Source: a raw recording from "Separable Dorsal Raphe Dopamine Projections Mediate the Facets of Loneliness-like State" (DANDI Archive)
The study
The authors ask how dopamine input from the dorsal raphe and social isolation affect the way central amygdala neurons represent social and non-social stimuli. Mice explore a three-chamber arena for 5 min, then for 10 min with an unfamiliar juvenile mouse under one cup and a new object under another.

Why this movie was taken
It is one of many sessions, recorded group-housed with or without red light on the dopamine axons, or after 24 h of isolation. Here a freely moving male DAT-Cre mouse (C395, intermediate rank, P146) was isolated for 24 h; its dorsal raphe dopamine neurons express ChrimsonR, but the red light is off. Central amygdala neurons express GCaMP7f (brighter when active), imaged by one-photon miniature microscope through a GRIN lens. Left: band-pass filtered, motion-corrected fluorescence. Right: change from each pixel's 25th percentile in this clip. The outer ring is the lens rim and can flicker with motion; dark halos round active cells come from the filter. The clip covers 59.7 s (200 frames, 0.3 s apart, each averaging 6 raw frames), starting 7.1 min into a 16 min recording, by protocol with juvenile and object present. Approach times and scale are not given.

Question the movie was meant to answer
Which amygdala cells, if any, change in activity during this phase, when, and where in the field?

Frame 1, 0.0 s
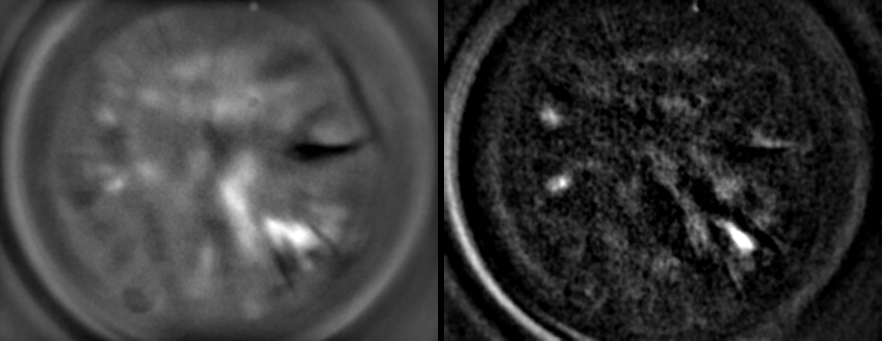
The central amygdala under this lens is a mostly GABAergic nucleus, whose neurons inhibit one another and project to brainstem and forebrain targets that shape arousal, defence and approach. Dorsal raphe dopamine axons reach it, and in other work those dopamine neurons become more responsive to social contact after isolation. This mouse has spent 24 h alone and, by protocol, now shares the arena with a juvenile and an object. With the red light off, ChrimsonR is not being driven, so any dopamine release should be the animal's own. Spiking opens calcium channels, and GCaMP7f turns the calcium rise into a brighter cell that outlasts the spikes.

At this moment activity is sparse. One elongated source beside a dark, probably vascular, streak stands far above its own baseline, and two compact, soma-sized sources near the opposite edge of the field are also raised. These three are probably neurons carrying calcium from recent firing, though a single frame cannot say whether they are rising or decaying. The broad bright band near the centre is only weakly above baseline, so much of its light is probably steady indicator fluorescence or out-of-focus neuropil. The bright rim arc suggests a slight lens shift, so faint edge-following signals beside vessels are doubtful.

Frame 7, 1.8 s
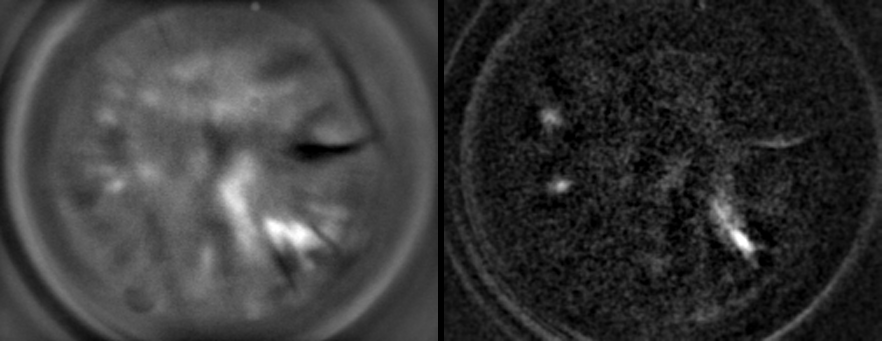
All three active neurons are slowly losing calcium. The two compact ones fade by about a quarter over 1.8 s without moving even as the rim settles, which strengthens the reading that they are cells rather than motion edges. GCaMP7f usually falls by half within a few tenths of a second after a lone spike, so this slow fade suggests tapering firing, or calcium clearing after a burst that began before the clip.

The elongated source looks constant in the change image only because it is saturated there. In the filtered fluorescence it also falls by about a fifth, at much the same pace as the compact cells, so its neuron is probably past its peak rather than holding its rate. In the last frames signal also appears between it and the central band. That could be a neighbouring cell becoming active, although the vessel edge nearby brightens too and a small tissue shift may contribute. The weak patches around it fade along with the rim arc, so they were probably motion. No new compact cell joins in, and activity remains confined to a few sources.

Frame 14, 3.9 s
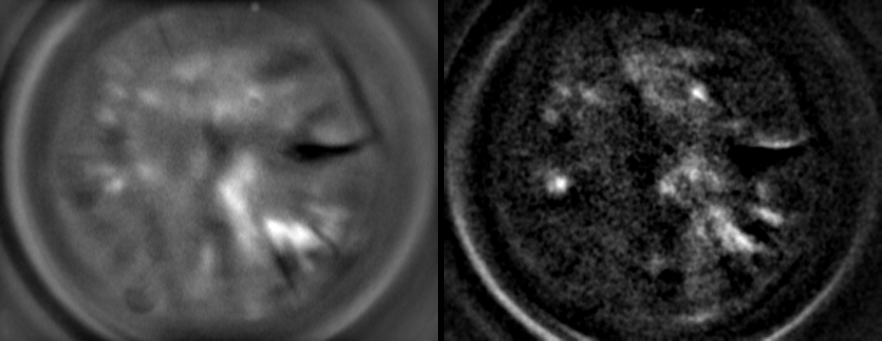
The amygdala moves from a few isolated active cells to a near-synchronous recruitment of neurons spread across the field. A compact source beside the central band emerges first, by 2.4 s. Then, between about 3.0 and 3.9 s, several neurons begin to rise together: the outlying compact neuron, which had dimmed until 3.0 s and now more than recovers; two neurons farther along that side; one in the broad bright region away from the vessels; one beyond the vessels that flank the elongated structure; and one at the upper end of the band.

The second compact neuron does not join. It keeps dimming gradually and is still at more than half its starting level, as expected if its firing is tapering. The elongated source also loses its sharp peak while neighbours rise.

Such tight timing is best explained by a shared excitatory drive or a brief release from inhibition, which the movie cannot separate. The diffuse rise around these cells could be neuropil calcium from the same input. The vessel and rim edges shift at this moment and may add to it, but displacement would not make only some compact cells rise. Without approach times, none of this can be tied to the juvenile.

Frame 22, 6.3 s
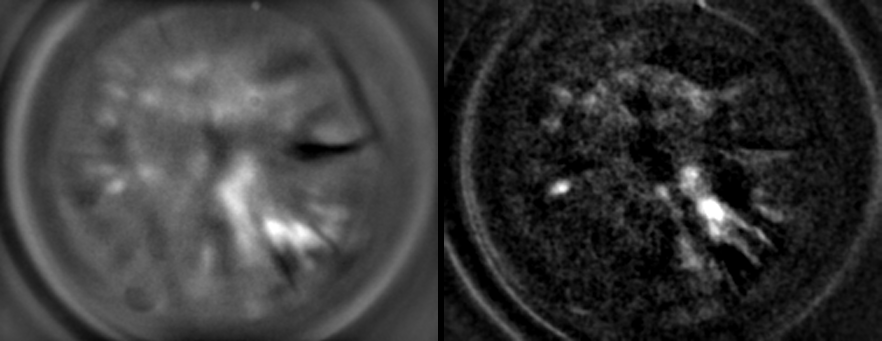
The recruited neurons now separate by how long they stay active. Along the central band, the neuron at the upper end rises steeply from 3.6 s and peaks near 5.1 s, then declines. Its neighbour at the near end of the elongated source follows within about half a second, is strong by 4.8 s and holds a plateau to 6.3 s. The first looks like a burst followed by tapering, the second like continued firing that adds calcium about as fast as it clears. Both stay bright at 5.4 s, when the rim signal is weak, so they are probably neurons. So short a lag fits the same input reaching cells with different excitability as well as it fits a relay or local inhibition.

The neuron in the broad bright region loses half its signal in about 1.5 s, a briefer burst. The outlying compact neuron peaks near 4.5 s and is still strongly raised, and the two neurons farther along its side also remain raised. The recruitment is therefore more than a passing flicker: its onset is shared but its decay differs from cell to cell. The thin streaks at 6.3 s follow vessel edges during a rim shift, so they are not good evidence of active processes.

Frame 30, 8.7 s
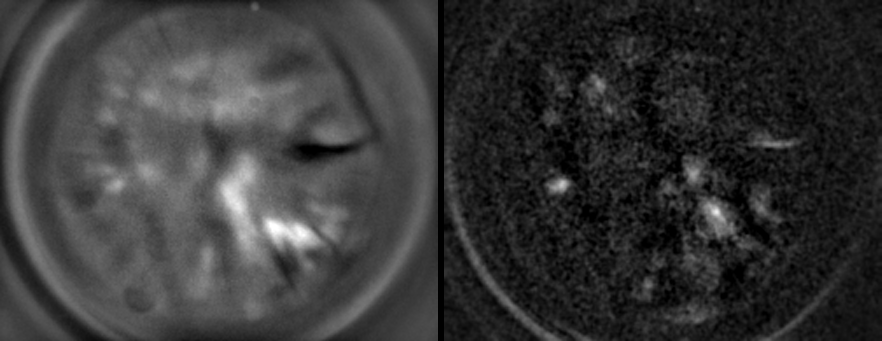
The recruited group is winding down, each neuron at its own rate, with little passing of activity to new cells. The neuron at the upper end of the band has lost about half its peak by 8.7 s. Its neighbour at the near end of the elongated source stays strong to about 7.8 s and is clearly weaker by 8.7 s. The outlying compact neuron fades slowly throughout, and the two neurons farther along its side sink smoothly toward baseline, as tapering calcium should. Declines spread over seconds are slower than GCaMP7f's usual decay after a lone spike, so firing probably tapers. Less excitatory drive or local inhibition could do this, and the movie cannot separate them.

A small source near the dark streak at the far side of the field flares at about 6.6 s and fades within two seconds, probably one brief extra burst. The streaks beside the elongated source vanish by 6.6 s and return at 7.5–8.4 s while the cell body persists, which supports tissue movement; some of the 6.3 s peak was probably inflated by it too. A spot across the vessels sharpens at 8.4 s and blurs at 8.7 s, so it is only a candidate response.

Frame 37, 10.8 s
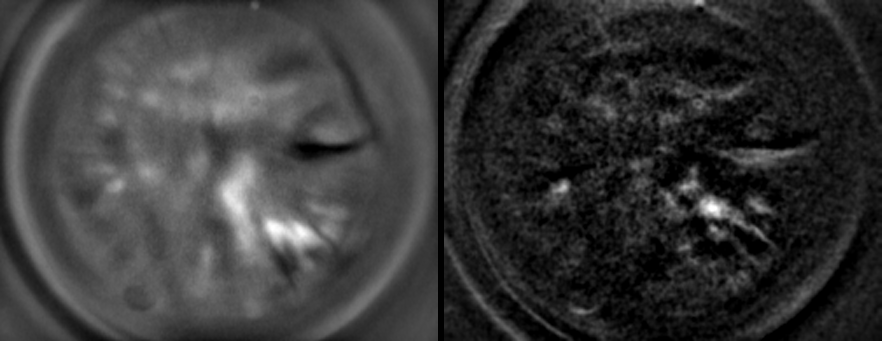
Activity stays confined to a few cells, with one probable addition. A neuron just across the vessels from the elongated source sharpens from a blurred patch by 9.0 s and is compact at 9.3 s, when the rim signal is weak. It is only a little weaker at 10.8 s, so the spot seen there at 8.4 s was probably the start of a modest response lasting a few seconds, although tissue movement may still affect its shape.

The neuron at the near end of the elongated source stays clearly raised throughout. Its later sharpening is weak evidence for renewed firing, because streaks along the neighbouring vessels and the rim strengthen with it; those streaks are probably displaced tissue edges rather than dendrites filling with calcium. The neuron at the upper end of the band and the outlying compact neuron continue their gradual declines without a step, so nothing suggests that either was abruptly shut off. The diffuse patch below the main source fades, perhaps as neuropil activity falls or focus shifts.

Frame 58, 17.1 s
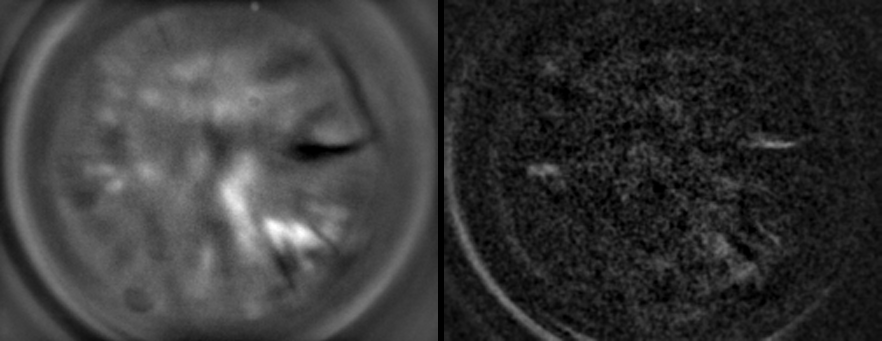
A new neuron fires beside the outlying compact cell while the group recruited earlier finishes clearing its calcium. The new source switches on at 14.4 s, is bright by 15.0 s and dims over the next two seconds, though it is still visible at 17.1 s. That course suggests a burst followed by tapering. The outlying neuron next to it had been sinking smoothly since about 5 s and was already low before its neighbour rose, with no step down at that moment. The close succession therefore gives little support for one cell inhibiting the other; separate inputs are the simpler reading.

The source at the near end of the elongated structure carries two things at once. Beneath swings that follow the vessel streaks, it declines slowly over the interval, as expected for calcium left by its earlier firing. Tissue displacement adds the extra brightness, most strongly around 13 s, and much of the rest disappears when the streaks vanish at 17.1 s. The upper-band neuron reaches baseline by about 13 s. The field is now nearly quiet, and nothing suggests broad recruitment.

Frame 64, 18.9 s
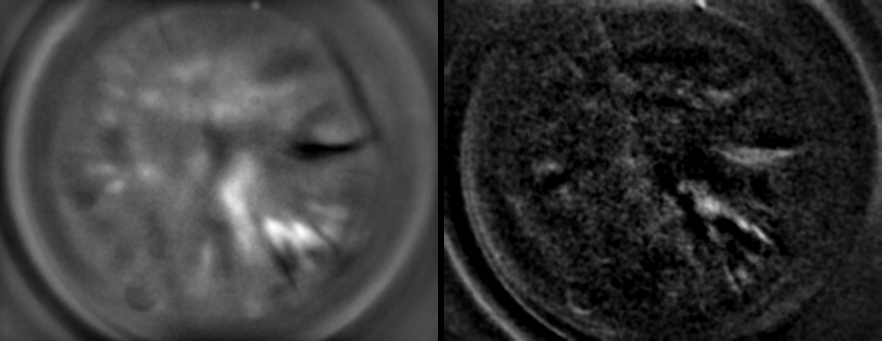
The amygdala stays mostly quiet, with one modest new candidate response. A rounded, blurred source appears by 17.4 s, across a dark gap from the upper end of the central band. It is clearest at about 18.0–18.3 s, just when the vessel streaks weaken, and has weakened, though not vanished, by 18.9 s as they peak. Because it does not follow the streaks, it probably reflects real calcium, from a neuron below the focal plane or a patch of neuropil receiving shared input. A slight focus change remains possible.

The neuron that fired beside the outlying cell near 15 s keeps fading slowly, as expected if its burst has ended and calcium is clearing. By 18.9 s its signal is broken up by the shift, so its true level is uncertain.

The elongated source appears to surge, but its thin streaks rise, dip and rise again with the rim and end flanked by dark bands. Tissue displacement probably explains most of this; some firing could be hidden beneath it.

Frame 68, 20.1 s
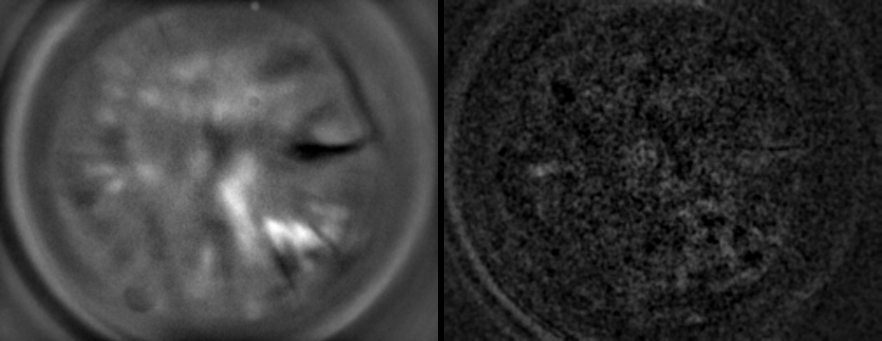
The amygdala under the lens is nearly quiet, with one neuron still clearly holding calcium. The elongated source drops from strong to near baseline between 19.2 and 19.8 s, together with the vessel edges and much of the rim signal. Calcium in separate structures would be unlikely to clear in such step, so the surge was mostly tissue displacement, and no sustained firing is evident once the tissue settles.

The neuron at the edge of the field behaves differently: broken up at 19.2 s, it becomes compact again by 19.5 s and stays modestly raised through 20.1 s. About five seconds after its bright phase, this is long for calcium clearing from a single burst, so it probably keeps firing at a low rate.

The rounded source near the upper end of the band remains as a faint blur, at a bit more than half its earlier height. Slow neuropil or out-of-focus calcium probably persists there, though it is close to noise.

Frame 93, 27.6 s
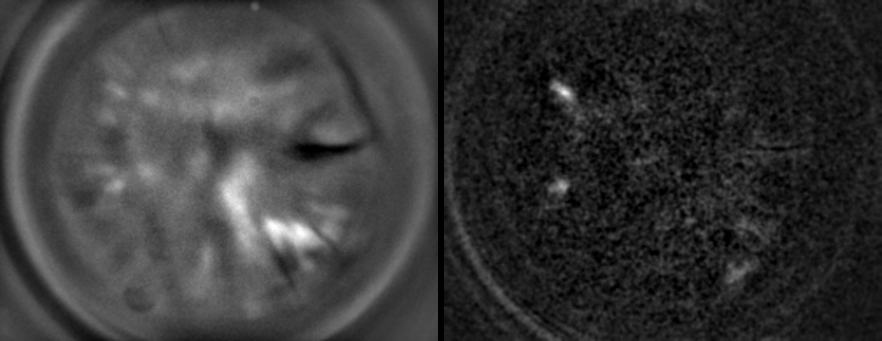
The amygdala leaves its quiet spell as separate, compact neurons become active in a staggered order. The outlying compact neuron, at rest since about 17 s, fires again: it starts to rise at 23.1 s, peaks at 24.3 s and slowly dims to 27.6 s, which suggests a burst followed by tapering firing. It lies exactly where the outlying cell was at the start, while the edge neuron beside it is still finishing its own decay, so this is the same cell's second active period rather than a new neighbour.

A small source near the dark streak at the far side is active from 23.1 to about 27 s. A neuron farther along the outlying cell's side, below its own baseline at 20.1 s, starts to rise at about 25.8 s and is strongest at 27.6 s. A third neuron, on the other flank of the elongated structure, builds up over the last two seconds. All of them keep their own time courses as the vessel streaks come and go, so tissue movement is a poor explanation. Onsets spread over three to four seconds favour partly separate drives over one shared input.

Briefer, weaker rises occur beside the band at 20–22 s and near the upper side neuron at 21.6 s. The rounded blur recovers at 21.3 s, then fades, consistent with slow calcium or focus change.

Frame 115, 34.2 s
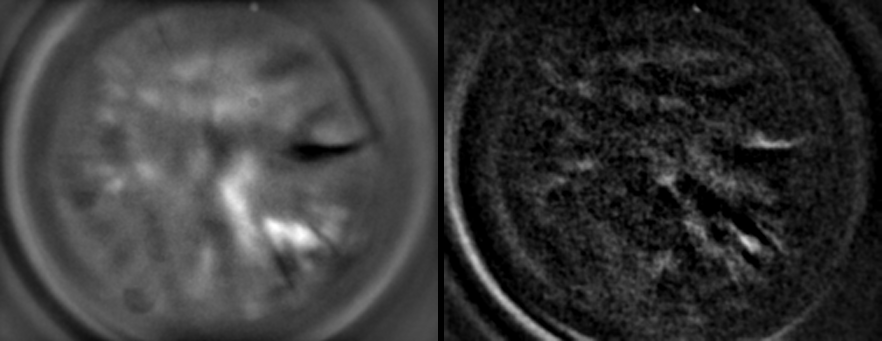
The episode dies down cell by cell, and activity then shifts to nearby cells. The outlying neuron and the neuron farther along its side dim gradually from 27.6 s, with decay times of about five to six seconds. By 33.0 s the first has about a quarter of its peak left and the second somewhat more, as expected when bursts end and calcium clears. The neuron on the flank of the elongated structure peaks a little later, near 29 s, holds most of its signal to about 32.1 s, then weakens, so its firing probably lasted longer. These unequal courses again favour partly separate drives.

Two new sources then appear. One lies in the elongated structure, toward its end away from the band. It rises at about 31.5–32.1 s and remains at 33.0 s, when the rim and vessel edges are calm, so a neuron there has probably fired and not all of this structure's signal is displacement. The other is a small source beside the dimmed side neuron that rises at 32.4–33.0 s and fades by 34.2 s, probably a brief burst.

By 34.2 s paired bright and dark edges follow the vessels during a rim shift, so the widespread patches are mostly tissue movement, not broad recruitment.

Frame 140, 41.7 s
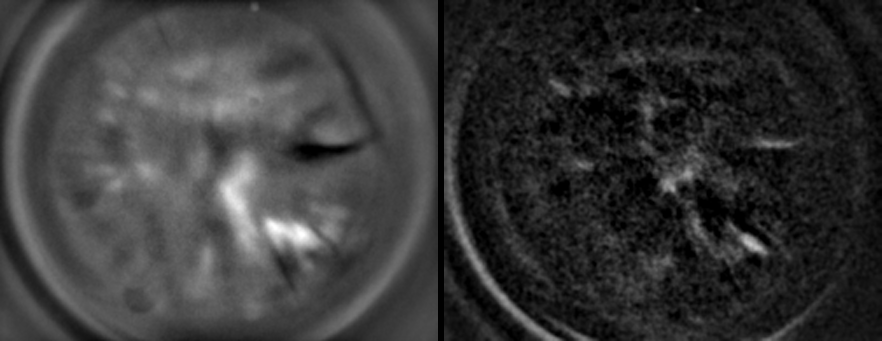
Central amygdala neurons in separate parts of the field become active one after another and overlap for several seconds. The neuron across the vessel from the far end of the elongated structure fires first, at 34.8–35.4 s, and has mostly faded by 36.6 s. Its neighbour at the far end surges from 35.1 s, peaks near 36.3 s, then declines over the next five seconds and is still raised at 41.7 s. The fast and slow decays side by side suggest a brief burst in one cell and a strong burst with tapering firing in the other.

The upper neuron on the opposite side, the same cell that fired at 27.6 s, is distinct by 36.6 s, strongest near 37.5 s and faint by 41.7 s; the small source beside it flares briefly at 35.7 s. The neuron beside the band, not the one at its upper end, climbs slowly from about 33 s to a peak near 37.5 s and stays raised. The longer-lasting cells persist at 39.3 s, when the rim is calm, so movement is a poor explanation.

The onsets are spread over about three seconds, unlike the tight common onset at 3–4 s. Shared input could still contribute, but cell-specific drives are needed as well. The diffuse spread around the band at 41.7 s returns with rim and vessel edges, so it is probably mostly displacement.

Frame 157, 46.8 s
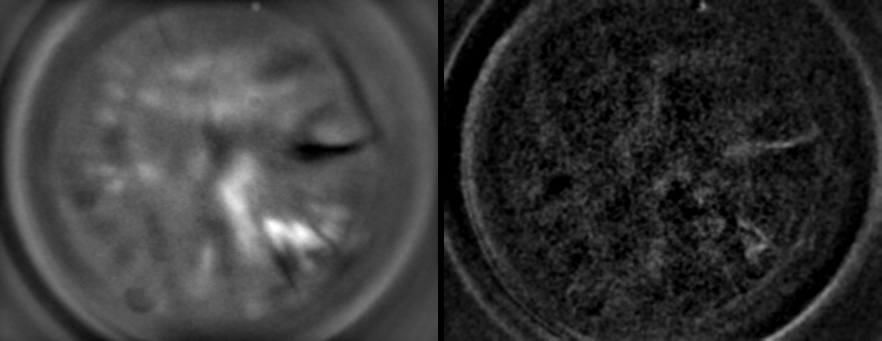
The overlapping episode ends with only small new responses, leaving the central amygdala nearly quiet. The neuron at the far end of the elongated structure lasts longest: at 43.5 s, with the vessel streaks weak, it is dimmer and blurred but clearly raised, so calcium really persists there about eight seconds after its first rise. That favours tapering firing over clearance from one burst. It weakens further by 45.9 s, and only a trace remains at 46.8 s, when the lens image shifts in a new direction, so its endpoint is uncertain. The upper neuron on the opposite side has only a faint trace after about 44.4 s. Near 45.5 s the neuron beside the band recovers a little, and the small source near the dark streak, active at 23–27 s, fires briefly again.

The outlying compact neuron is at rest. It shows below its baseline only because that baseline was set while it still held calcium from earlier bursts; its fluorescence has drifted down without a step since its burst at 24 s. This fits a silent cell clearing calcium. It does not show active inhibition, although that cannot be excluded. The small source beside it flickers with the vessel streaks, so it is not a secure response.

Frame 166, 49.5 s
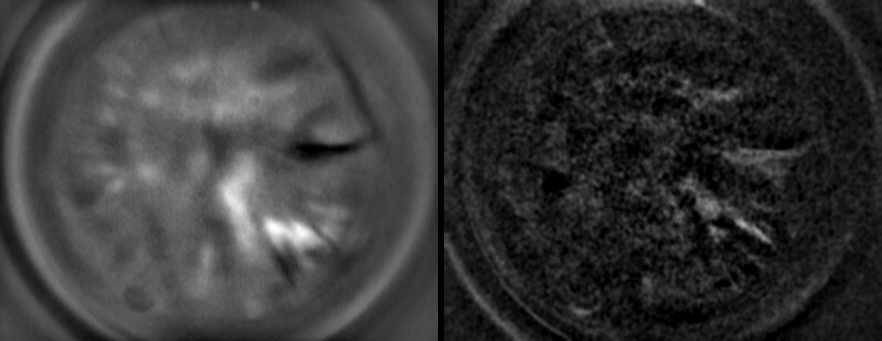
The central amygdala stays mostly quiet, with weak candidate signals and no multi-cell recruitment visible yet. The neuron beside the central band is still faintly visible at 47.4–47.7 s, weaker by 48.3 s and lost by 48.6 s. It has been fading since its peak at 37.5 s, so this is probably the tail of that response, made briefly sharper as the vessel edges shift, rather than a new burst.

At 48.6 s, when most streaks weaken, no neuron stands clearly above baseline. The far-end neuron's long calcium signal has sunk to a trace and reaches baseline by about 49.5 s, settling the uncertainty I left at 46.8 s.

A rounded patch at the near end of the elongated structure then appears at 49.2 s and strengthens by 49.5 s. It may be the neuron there starting to fire, but a thin streak and other vessel edges brighten with it, so tissue movement probably contributes most. The outlying neuron remains at rest throughout.

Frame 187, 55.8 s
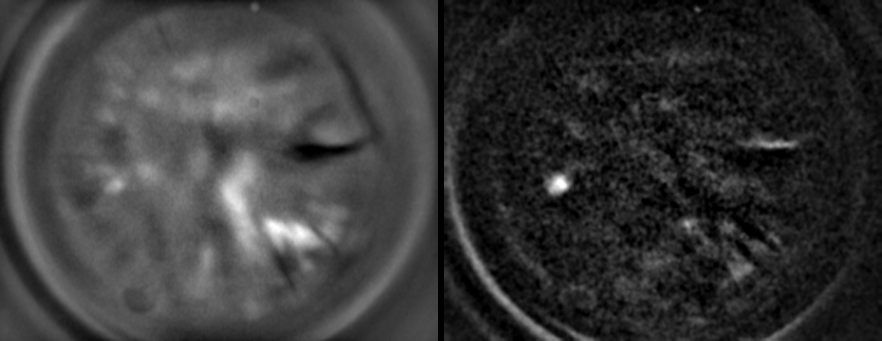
A second near-synchronous recruitment sweeps the central amygdala, and one neuron carries it on. Between about 49.8 and 50.7 s several separated neurons rise together: the one in the broad bright region peaks at 50.1 s and is nearly gone by 52 s, one beyond the vessels flashes more weakly, the upper side neuron peaks near 50.7 s, and the outlying neuron leaves its rest. These cells also rose together at 3–4 s, so the same input, or the same pause in inhibition, may have returned. The lens image is displaced the opposite way this time and is steady while they rise, so tissue movement is a poor explanation.

The outlying neuron continues long after the others. It is distinctly raised by 51.0 s, reaches its level of 52–53 s in about two and a half seconds, its strongest of the clip, and stays bright and compact to 55.8 s, which suggests repeated firing rather than one spike. It lies where the cell active at 0–14 s and 24 s lay, so this is that cell's third active period. New excitation or release from local inhibition could sustain it, and the movie cannot tell which.

The patch at the near end of the elongated structure widens beside dark bands until 54.6 s, then collapses as the tissue settles, so it was mostly displacement.

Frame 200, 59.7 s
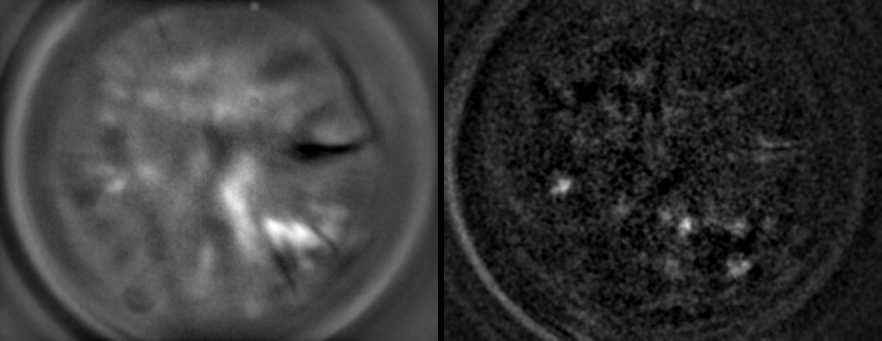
The outlying neuron is now winding down. Its calcium falls by about half from 55.8 s but is still clearly raised at 59.7 s, and the cell stays in place through shifts in both directions. More than eight seconds above baseline suggests firing that tapers, rather than clearance after one burst.

A second neuron, on the flank of the elongated structure where one was active at 27–32 s, peaks at a lower level near 57 s and then declines slowly. It remains at 58.5 s, when most vessel streaks vanish, so it is probably a modestly active neuron or out-of-focus calcium.

A small source on the lower part of the central band, separate from the neuron at the near end of the elongated structure, is weakly raised from 55.8 s onward, partly shaped by the shift. It then strengthens over the last second and is compact at 59.7 s. The neuron there has probably begun a stronger burst, but the clip ends before its decay could confirm it. Whether any of this activity relates to the juvenile remains unknown.

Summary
Central amygdala neurons are mostly GABAergic and inhibit one another, so sparse, shifting activity is plausible here. GCaMP7f reports their firing as calcium that outlasts the spikes. For most of this minute only a few neurons at a time were active, but twice several rose together. The larger recruitment began at about 3–4 s: neurons across the field rose within about a second, then decayed over one to several seconds each. The field was nearly quiet by 20.1 s. Neurons then fired in staggered order from 23 to 29 s, and again from 34.8 to 37.5 s, when a neuron at the far end of the elongated structure stayed raised until about 46 s. The second joint rise came at about 50 s and shared several cells with the first; one of them stayed active to the end. Shared input probably triggers the joint onsets, while unequal decays and the staggered episodes suggest cell-specific drives.

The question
The movie answers this partly. Several compact, probably neuronal sources change activity. The outlying neuron near one side is already active at 0 s, fires again at 3.3 s, and has further active periods starting at 23 and 50 s, with rests at about 17–23 and 37–50 s. A neuron beside it responds at 15 s. A neuron farther along that side responds at about 4, 27.6, 37.5 and 50.7 s. One in the broad bright region responds at 3.9 and 50.1 s. The upper-band neuron responds mainly at 4–12 s, the one beside the band at 3–6 and 34–46 s, and the far-end neuron at 35–46 s. The neuron at the near end of the elongated structure responded at about 4–15 s, but its later signal is mostly tissue displacement. The movie cannot say whether juvenile, object, isolation or dopamine caused any change, since it lacks approach times and enough comparison sessions.

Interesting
The two joint onsets, at 3–4 and about 50 s, involve more cells than chance timing predicts (moderate to high confidence for the first, moderate for the second). The tissue was displaced in opposite directions at the two times, which argues against movement. A common excitatory input or brief disinhibition could do it. In slices, dorsal raphe dopamine terminals evoked fast glutamate currents in 17 of 21 central amygdala neurons [PMC4752823], so they are one candidate among many. Aligning these moments to behaviour, or silencing the input, would test it.

The outlying neuron's low signal before 50 s is mostly rest judged against a baseline raised by its own earlier activity, not evidence of inhibition. Its trace over the whole recording, aligned to behaviour, would test for state- or target-related firing.

Decay times differ widely: about one second in some responses and five to eight in others, even between neighbouring cells. The indicator alone cannot explain the slow ones, so tapering or repeated firing is likely (moderate confidence), although out-of-focus calcium could contribute. Deconvolution, calibrated by electrophysiology with GCaMP imaging, would estimate firing. Comparing sessions could show whether isolation or dopamine-axon stimulation alters duration or joint recruitment.

